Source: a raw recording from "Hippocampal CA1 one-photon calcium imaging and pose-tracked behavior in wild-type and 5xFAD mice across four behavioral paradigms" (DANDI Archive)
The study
A collection of 201 sessions from 47 mice in open fields and a contextual fear task, some given saline or MK-801, made for asking how CA1 cells represent place, movement, objects and context across days, genotypes and treatments.

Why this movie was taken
It is one memory test among many, not chosen for its content. A freely moving wild-type male, 11 months old, is back in the chamber where 7 days earlier it got a footshock, then saline (control); it first explored the chamber a week before that. No shock or injection today. Dorsal CA1 is filmed through a GRIN lens; GCaMP6s brightens as calcium rises in neurons. Left: fluorescence. Right: local dF/F above each pixel's 30th percentile, diffuse background removed, black 0 to white +38.8%; field-wide changes show only on the left. The clip covers 59.43 s from 209 s into the session; 10 raw frames averaged per frame (about 0.34 s), rigid motion correction, 2.5 µm pixels. The animal is not shown. Scored freezing: 13.4-15.1, 19.4-20.4, 22.5-24.1, 24.5-27.0, 48.2-50.6, 53.4-54.4, 55.1-57.8 s. Body motion index is highest at 6-8 s.

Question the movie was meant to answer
Which spots in the field change brightness, when, and does any change accompany movement or freezing?

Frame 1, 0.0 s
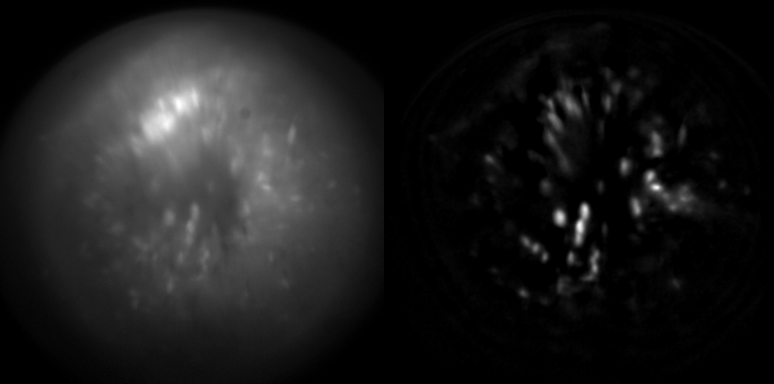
Neurons of dorsal CA1, most of them probably pyramidal cells, are being filmed through a GRIN lens while the mouse revisits the chamber where it was shocked a week earlier. From other work, CA1 pyramidal cells receive CA3 and entorhinal input, fire sparsely and in bursts as place cells, and help to retrieve contextual memory, which mice can express as freezing. Spikes open voltage-gated calcium channels, and GCaMP6s reports the calcium with a decay of around a second or longer, so each bright spot reflects recent firing, not single spikes. The test is whether particular cells change with movement or freezing; no freezing is scored until 13.4 s.

A scattered subset of the population is already above its own baseline. Compact spots, probably somata, stand out strongly on one side of the dim centre, including a tight row of active cells, and another cluster is active across from it. The brightest patch in raw fluorescence shows only moderate dF/F, so much of its light is probably standing: dense expression or out-of-focus neuropil. The outward-stretched spots and streaks could be processes or cells smeared by lens aberration. With no earlier frame, I cannot tell whether these transients are rising or decaying.

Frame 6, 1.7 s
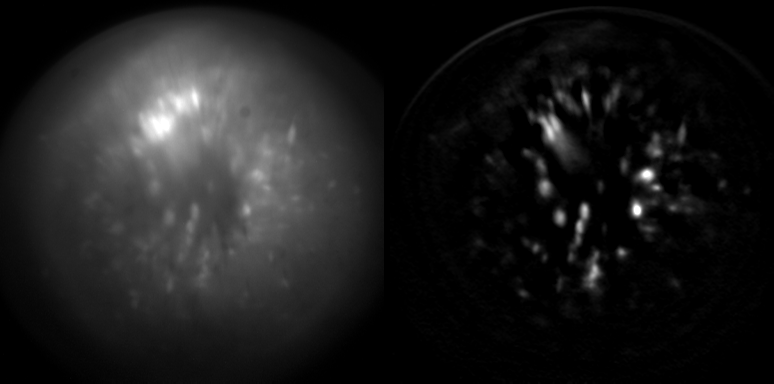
The active set in CA1 is turning over: one group of cells is losing calcium while another starts firing. The tight row, its round neighbour and a short chain of cells beyond them fade gradually, so these transients were already decaying at the start, as expected when firing stops and calcium is pumped out and buffered. From about 1.0 s, two somata in the cluster across the dim centre brighten steeply, reaching the top of the scale by 1.7 s, while the hazy neuropil or deeper cells beside them dim. A fast rise set against slow decay is what GCaMP6s gives after a burst of spikes.

The brightest raw patch also rises, with a diffuse tail toward the centre, so its light is not only standing, as I suggested; out-of-focus cells or dendrites there are probably active. A thin arc at the lens edge hints at slight tissue shift, but opposite changes in close neighbours argue against motion as the main cause. No freezing is scored, so this turnover occurs outside it.

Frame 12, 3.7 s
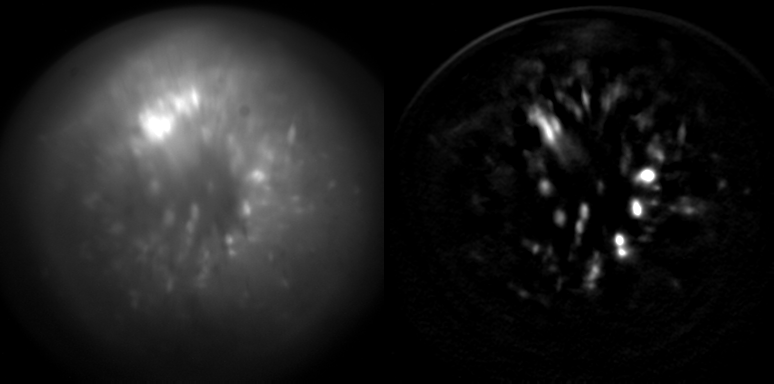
A second pair of CA1 cells now joins the active set while the two somata reported earlier keep their calcium high. The new pair lies beside the dim centre, next to those two. Only one of its spots was faintly active and fading until 2.7 s; from 3.0 s both rise together, reaching the top of the scale by 3.7 s and appearing in raw fluorescence too. Both probably burst within the same few hundred milliseconds, through shared input or a shared place or state signal. One cell plus its process, or light leaking between neighbours, could also look like this.

The upper of the earlier somata dims slightly by 2.7 s, then brightens and broadens again, so it probably fired a further burst. The tight row and its round neighbours keep fading, as does the diffuse tail of the bright patch after about 2.4 s. This recruitment precedes both scored freezing and the movement peak, so neither is needed for it; but the mouse is already moving well above its average for the clip, so a contribution from movement cannot be excluded.

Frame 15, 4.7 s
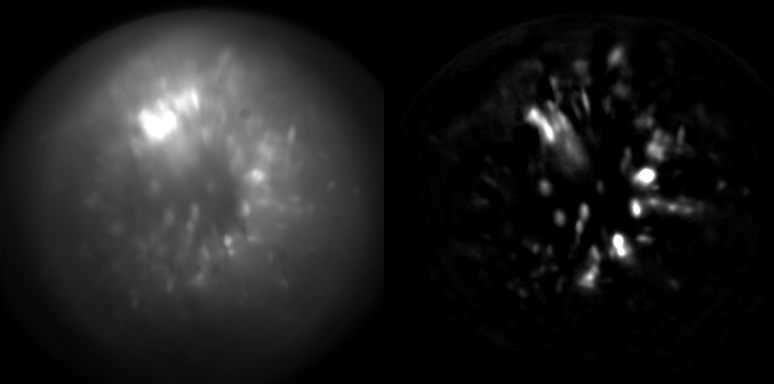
CA1 reaches its widest activation so far, on both sides of the dim centre. At the bright patch, a cell at the outer edge climbs toward the top of the scale and the diffuse tail brightens strongly between 3.7 and 4.7 s, in both views, suggesting renewed firing in out-of-focus cells or neuropil. Fluorescence across the whole field has also risen by about 8% since 3.0 s, faster than lamp drift or bleaching would produce; summed neuropil and deeper-cell calcium is likely, though blood flow or movement of the optics could add to it.

From the lower of the first two somata, a beaded streak strengthens outward: a faint outer haze at 3.7 s becomes a nearly continuous line by 4.7 s, while the soma itself shrinks and dims slightly. These opposite courses suggest separate sources, probably a row of cells or crossing processes rather than that cell's own dendrite. Hazy cells beside the other soma also brighten, as does a spot toward the lens rim from 4.4 s. The upper soma and the later pair stay high, consistent with continued firing or slow GCaMP6s decay. The rim arc vanishes between 4.4 and 4.7 s, so a small tissue shift may sharpen the streaks, but not cause rises already under way. The mouse is moving throughout, though its movement peak and first scored freezing are still ahead.

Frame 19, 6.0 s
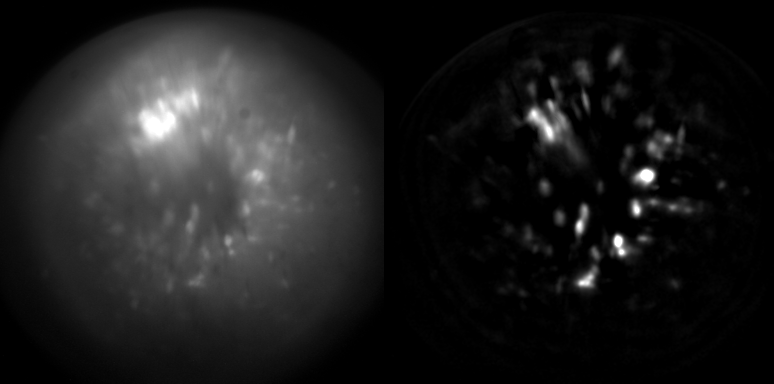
CA1 activity now shifts to the opposite edge of the dim centre, while cells recruited earlier begin to lose calcium. There a cell of the tight row that was fading since the start fires again: it roughly doubles in brightness, stepping up between 5.0 and 5.4 s and then holding, while the row's inner cell keeps its level. The two now stand out as an elongated pair. The same source thus fires twice within about five seconds, as a place cell could on continued presence in its field, though position is unknown. Further out, a cluster also gains calcium along its outer edge as its inner part fades, so neighbouring cells there are probably active at different times.

The late-recruited pair shrinks and loses its surrounding haze, the beaded row dims slightly, and the bright patch's diffuse tail fades again, all slowly enough for GCaMP6s decay after firing drops. The upper soma stays at the top of the scale, so it may still be firing, but clipping could hide a decline. Neighbours keep their positions, arguing against tissue shift. The new burst precedes the movement peak, which is only beginning at 6.0 s.

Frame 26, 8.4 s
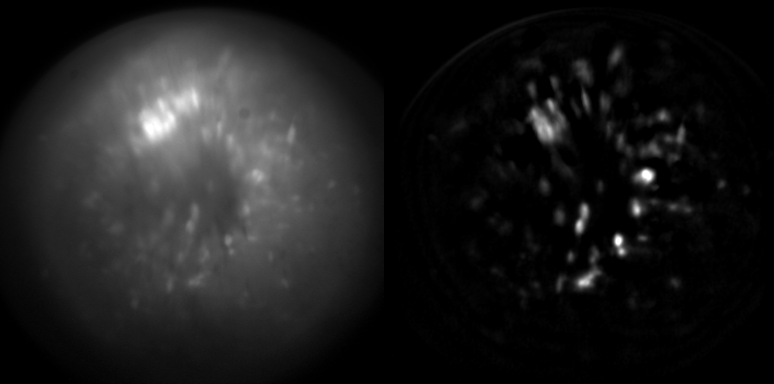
During the strongest movement, CA1 shows no shared burst: most cells already active lose calcium, while a few others are recruited. The beaded row, the late-recruited pair and the bright patch's inner streaks and diffuse tail dim gradually from 6.0 to 8.4 s, as expected when firing drops and GCaMP6s unbinds calcium. The upper soma loses its hazy shoulder, but its core stays clipped, so it may still be firing or only decaying from a high peak.

One small cell beyond the outer end of the elongated pair brightens by 6.4 s and holds. From about 7.7 s, small spots emerge around the hazy cluster above the upper soma and toward the bright patch, while part of the original cluster fades. These are probably different neighbours becoming active as place or state input changes. The rim arc returns then, so a slight tissue or focal shift could contribute. Timing alone cannot tie either recruitment to movement, and freezing has not begun.

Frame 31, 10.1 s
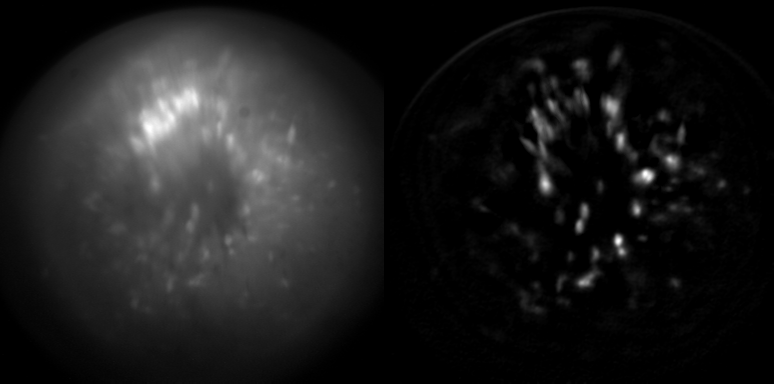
CA1 starts a new round of recruitment just after the movement peak, while most of the earlier set keeps losing calcium. A tapered cell at the edge of the dim centre, inward from the bright patch, brightens steadily from 8.7 s, and a thin streak later links it toward the patch. On the other flank, a compact spot rises by 9.1 s, a broader, hazier neighbour follows at 9.4 s, and another cell beside the upper soma joins from 9.7 s. This staggered order suggests separate bursts, probably as place or behavioural state changes, rather than one population event.

The elongated pair, the late-recruited pair and the patch's main body dim slowly, fitting GCaMP6s decay; the upper soma also begins to dim.

The rim arc strengthens through 9.7 s and fine forked edges appear beside the patch, so tissue or focal shift may shape those streaks. It explains the sequential rises less well, because nearby bright cells hold position. Freezing is still over 3 s away.

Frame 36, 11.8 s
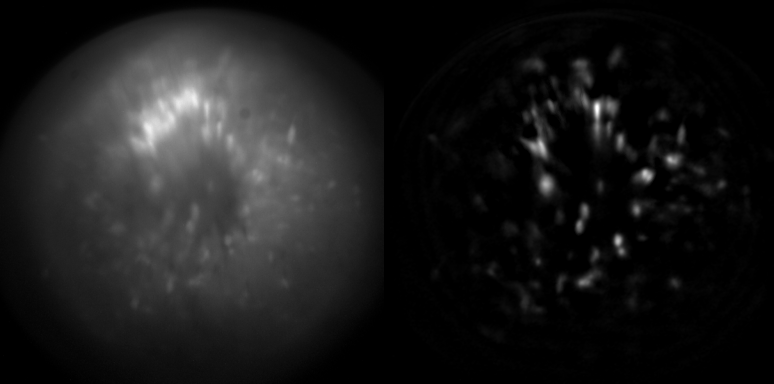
CA1 recruits another source in the gap between the bright patch and the hazy cell that became active at 9.4 s. Faint at 10.4 s, it climbs steadily to become one of the brightest spots by 11.8 s, with a tail toward the dim centre, and it also stands out in raw fluorescence. A climb lasting over a second suggests repeated firing that adds calcium faster than it is cleared, rather than one brief burst. The hazy neighbour dims meanwhile, so the two are probably separate cells. The tail could be a dendrite, a second cell or lens smear.

The upper soma, the late-recruited pair and much of the patch keep dimming slowly, so the active set is still turning over. The tapered cell becomes rounder and the forked edges above it brighten at 11.8 s, just as the rim arc fades; a focal shift may explain these late changes, but not the earlier climb. This recruitment precedes scored freezing by over a second, so it cannot be assigned to freezing.

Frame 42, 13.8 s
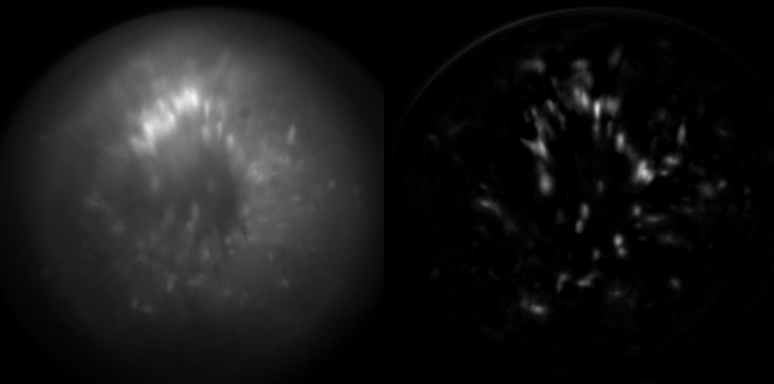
CA1 enters the first scored freezing bout without a population-wide burst or silence, but its overall level is sinking: fluorescence across the field drops about 6% from 11.8 to 13.8 s, mostly before and at freezing onset, as the mouse moves less. That is too fast for bleaching; falling neuropil and deep-cell calcium would explain it, though blood flow is possible. Within this decline, small groups keep taking turns. The edge of the bright patch gains calcium from about 12.1 s, a cluster across the dim centre brightens by 13.1 s, and a thin streak on the flank beyond the tapered cell emerges from 13.1 s.

Closest to freezing onset, a new lobe appears beside the upper soma: absent at 13.1 s, faint at 13.4 s and bright by 13.8 s, with a matching raw rise. A neighbour of that fading soma has probably just fired, though renewed firing in the soma's own dendrite could look similar. The source that climbed by 11.8 s only dims, as do its hazy neighbour, the tapered cell and the late-recruited pair, consistent with GCaMP6s decay.

The rim arc returns from 12.1 to 12.4 s, so a focal shift may help reveal the thin streaks. One onset cannot show whether the new lobe relates to freezing.

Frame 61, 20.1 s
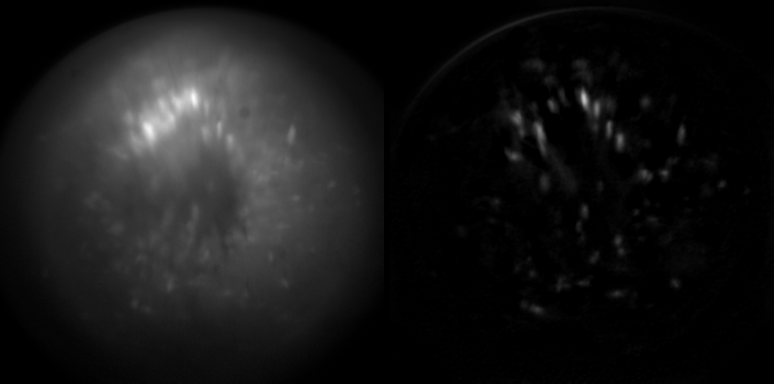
CA1's active set thins to its sparsest so far: the strongly active area shrinks by about three quarters between 13.8 and 19 s, mostly through slow calcium clearance. The lobe beside the upper soma peaks near 14.1 s, inside the first freezing bout, and halves in under 3 s. The source that climbed by 11.8 s, the tapered cell and the flank streak dim steadily too, with no step when freezing ends at 15.1 s. Thinning continues through the more mobile seconds at 16-18 s, so the low level does not simply mirror immobility.

Other cells follow their own courses. The soma between the bright patch and the lobe brightens again by 14.4-14.8 s, during freezing, and fades slowly. A compact cell outside the tapered cell appears at 15.8 s, peaks near 17 s, then decays, entirely between freezing bouts. A spot nearer the patch rises from 18.5 to 18.8 s, before the second bout, and a patch-edge cell gains calcium as that bout begins.

At 20.1 s, during freezing, the patch's edge and outer flank brighten and a diffuse streak reaches into the dim centre. These could be new bursts, but the rim arc is stronger and the patch sharper then, so tissue or focal shift may contribute.

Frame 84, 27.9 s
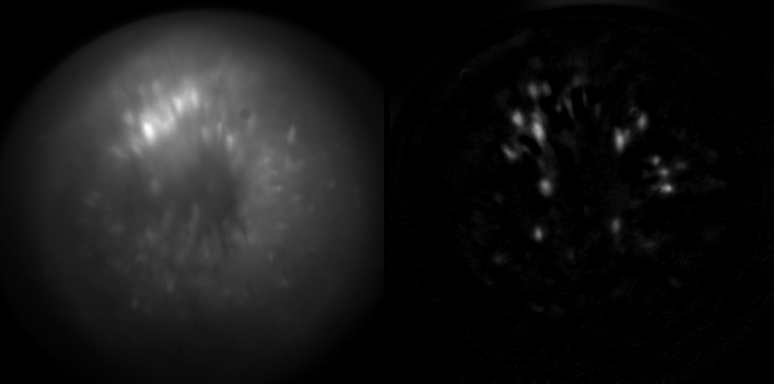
CA1 now concentrates its activity in a small set of strongly active cells that outlasts two freezing bouts (22.5-24.1 and 24.5-27.0 s), while many weaker, scattered cells fade. The cell at the patch's inner edge and a soma across the dim centre climb before freezing, reach a plateau by about 22 s and hold it until 24 s, through the first bout. The first cell's continued rise makes the patch-edge signal and streak at 20.1 s likelier to be calcium than focal shift alone. The streak fades by 25.2 s while the soma stays bright, so it is probably a dendrite clearing faster or a separate source.

Recruitment continues within the bouts. The tapered cell, now round at the streak's tip, fires again by 21.8 s and once more at 25.2-25.5 s. The far soma's neighbour and two patch cells rise at 22.8-23.5 s, during the first bout, and a compact cell along the dim centre's border at 24.8-25.2 s, during the second. A flank cluster that began by 25.2 s gains its strongest spot at 26.5-27.2 s, as the second bout ends, then dims slightly. Freezing therefore does not silence CA1, and sustained firing accompanies this quiet period, but starts and stops do not follow the bouts. New forked edges at 27.9 s suggest tissue shift.

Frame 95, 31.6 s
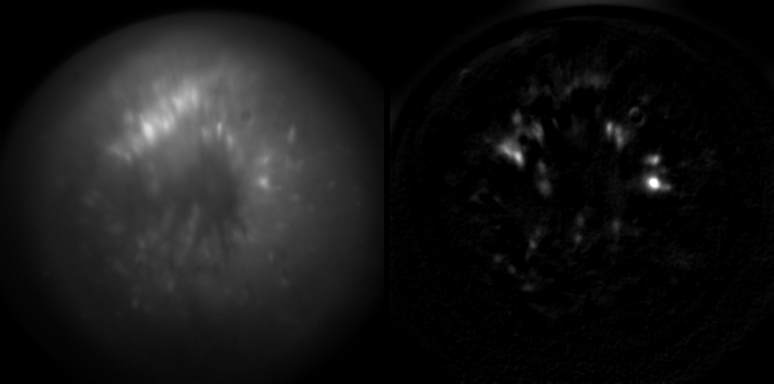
A single CA1 cell in the flank cluster now produces one of the strongest transients so far, while most of the set active at 27.9 s loses calcium. This cell lies just inward of the cluster's brightest spot. It is faint at 29.2 s, climbs steeply by 29.5 s, saturates by 30.2 s and is still clipped at 31.6 s, and it also stands out in raw fluorescence. Its adjacent spot persists only as a dimmer tail, so a neighbour has probably burst rather than the original cell, and further spikes may be sustaining the signal.

Another cell joins beside the far soma at 30.2 s, as that soma dims. The streak-tip cell, the patch's inner-edge cell and the deeper compact cells fade gradually, fitting GCaMP6s decay. The patch's outer flank gains calcium from 28.5 s, but its sharp brightening at 31.6 s coincides with stronger rim and ring edges, so tissue shift may contribute.

No freezing is scored here, so such strong, lasting activity does not require it, weakening the link to immobility I suggested.

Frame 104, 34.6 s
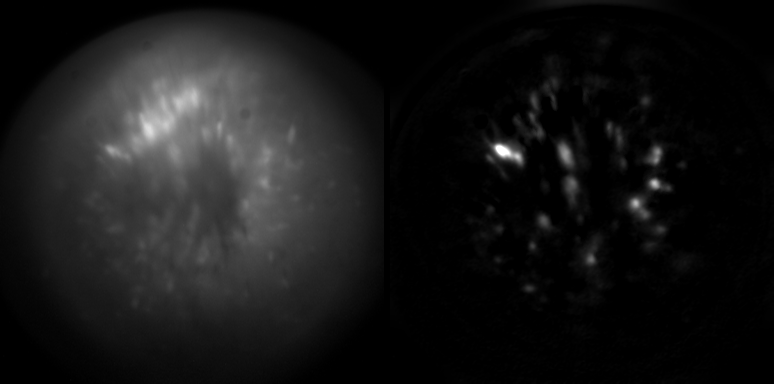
CA1 switches from single-cell recruitment to near-simultaneous activation of several scattered sources, after one cell on the bright patch's outer flank has fired strongly. That cell saturates by 32.2 s and stays clipped through 34.6 s, with a matching raw rise, so the sharp brightening at 31.6 s was mainly calcium, not the tissue shift I raised. The flank-cluster cell that was saturated then dims gradually, fitting GCaMP6s decay, while a neighbour toward the dim centre appears faintly at 32.2-32.6 s and climbs steadily from 33.6 s, probably through repeated firing.

At 34.2-34.6 s, two elongated sources inside the dim centre rise steeply together, small cells around the centre's border brighten too, and fluorescence across the whole field climbs. More sources start within this second than chance alignment of separate bursts would give, so a shared input or state change is likely. It coincides with one of the mouse's more mobile spells, not with freezing. Sharp-wave ripples, which belong mainly to sleep, immobility and consummatory behaviour (PMC5263253), are therefore a weaker candidate, and no electrical recording tests them. The faint ring and rim edges fade at the same moment, so a focal shift could exaggerate the synchrony.

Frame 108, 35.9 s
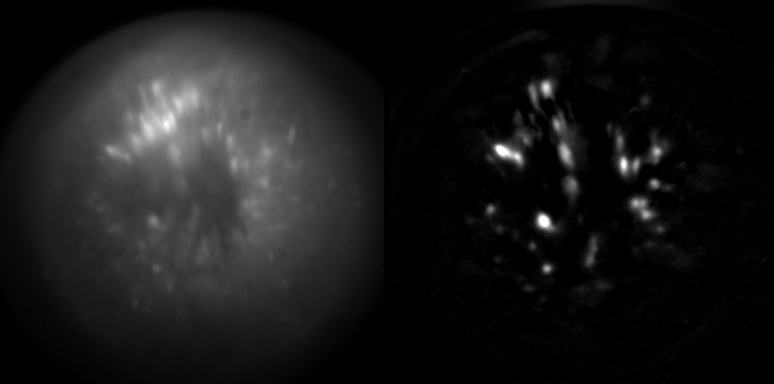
The joint activation of CA1 spreads across the field, then splits into cells that fire briefly and cells that keep firing. By 34.9 s sources around the whole border of the dim centre have brightened. The central elongated sources and the deep streak peak by 34.9-35.3 s and fade, fitting one short burst followed by GCaMP6s decay. A soma on the flank below the outer-flank cell instead climbs to saturation by 35.6 s, with a clear raw rise. A cell at the bright patch's outer edge and one across the centre also keep climbing, probably through repeated firing.

Recruitment is staggered too: a source above the upper central one emerges from 35.3-35.6 s, and a neighbour of the cell across the centre is bright by 35.9 s. These differing courses, with orderly decay in each source, make focal shift a poor explanation for the event. Fluorescence across the field has gained about 10% since 33.9 s. A recruitment lasting over a second is long for a single ripple; in other mice, CA1 ensembles also synchronise during locomotion in a new environment, outside contralateral ripples and locked to theta (PMC12517686). The mouse is mobile and no freezing is scored, so movement or a change of place is a plausible driver.

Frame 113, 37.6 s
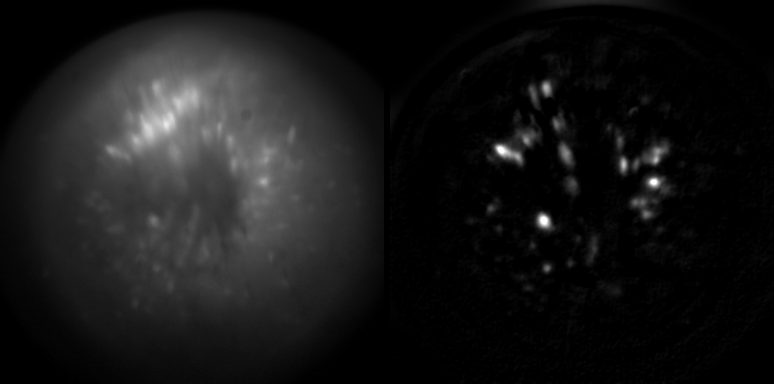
CA1's broad activation now decays, leaving a few strongly active cells, and one of them has just fired again. In the flank cluster across the dim centre, the cell that was saturated at 30.2-31.6 s had decayed to under half of that by 35.9 s; it now climbs back to the top of the scale by about 36.9 s, with a matching raw rise. This is a second burst in the same source, some two seconds after the joint activation began, so it probably answers its own input, such as a place signal, rather than a single shared pulse at 34.2-34.6 s. The hazy cluster just above it also spreads and gains calcium from 36.6 s, probably as adjacent cells fire.

Meanwhile the central elongated sources, the deep streak and the inner cells across the centre dim gradually together, as expected when firing drops and calcium is cleared. The flank soma stays clipped and the outer-flank cell starts to dim, so continued firing and slow decay cannot be separated in the soma. Rim edges return at 36.9 s, after the cell's rise began, so tissue shift is unlikely to cause it. No freezing is scored here.

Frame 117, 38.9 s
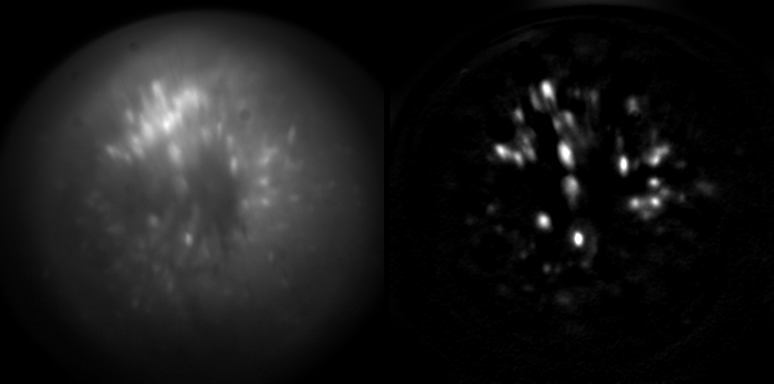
CA1 recruits one cell strongly, then many of the sources from the earlier joint activation brighten together again. Beside the deep streak, a compact cell, barely visible at 37.6 s, appears at 37.9 s and climbs to saturation by about 38.6 s with a matching raw rise, probably through a burst with further spikes. It sits at the outer end of the tight row active at the start, so it may be one of those cells firing again. Across the dim centre, adjoining cells also gain calcium from 37.9 to 38.3 s, while the cell near the lens rim, the flank soma and the outer-flank cell dim gradually, fitting GCaMP6s decay.

From 38.6 s, both central elongated sources re-brighten, and by 38.9 s the cell at the opposite inner border and several patch-edge sources rise too, with another rise across the whole field. About as many sources start as in the first event, but most are different ones; the two central sources are among the minority that join both. Their return about 4 s later suggests a recurring shared input. The mouse is then in its second most mobile spell of the clip and is not freezing, which favours a movement- or place-related input over a ripple. The bright patch's raw texture also changes at 38.9 s, so focal shift may exaggerate the synchrony; it explains the compact cell's earlier, isolated climb poorly.

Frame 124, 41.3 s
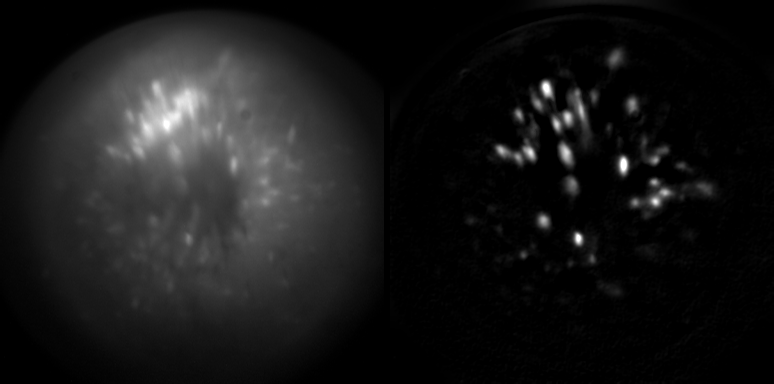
CA1's second joint activation breaks up as the first did: some cells clear calcium while others keep it high or join late. Both central elongated sources peak by about 39.3 s and dim gradually, fitting one short burst followed by GCaMP6s decay. The cell at the opposite inner border instead climbs to saturation by 39.6 s and holds, probably through repeated firing; the compact cell beside the former deep streak also stays clipped.

New recruitment follows along the bright patch's central side. A thin streak strengthens from 39.6 s, and between 39.6 and 40.3 s an isolated source appears beyond it near the rim, with an elongated raw signal. Faint lines between them hint at a dendrite, but separate cells or lens smear are possible. The rim arc strengthens too, so focal shift may sharpen these streaks; it explains the steady central decay poorly. No freezing is scored.

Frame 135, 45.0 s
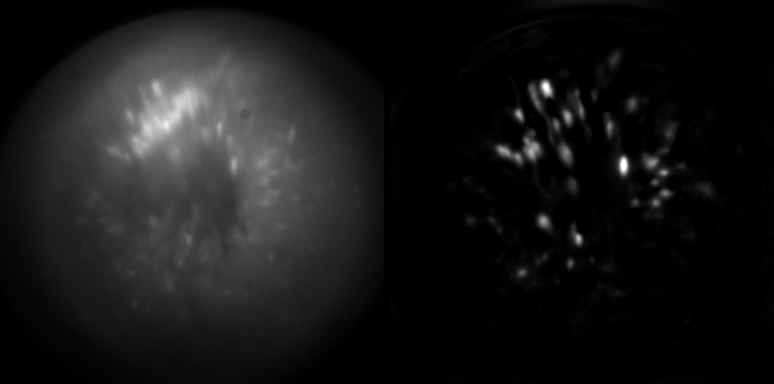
CA1 mainly clears calcium left by the second joint activation, with only a few cells firing until the last frames. Both central elongated sources, the cluster across the dim centre and the source near the rim dim gradually, fitting GCaMP6s decay. The streak on the patch's central side fades after about 42.0 s, so it was probably calcium rather than focal shift alone.

Against this decline, a cell just outward from the clipped inner-border cell brightens by 41.6 s and stays active, and the round flank soma that saturated at 35.6 s fires again at 42.6 s before slowly dimming. These separate starts suggest individual bursts, with some cells firing repeatedly. The inner-border cell sags at 43.0 s and is back at the top of the scale by 45.0 s, so it too has fired again.

At 44.7-45.0 s, a patch-edge cell and several spots across the centre and in the flank cluster rise within the same second. This looks like a small shared recruitment, weaker than the two joint activations and no larger than chance overlap could give. The patch's raw texture and fine edges change too, so tissue or focal shift may add haze. No freezing is scored.

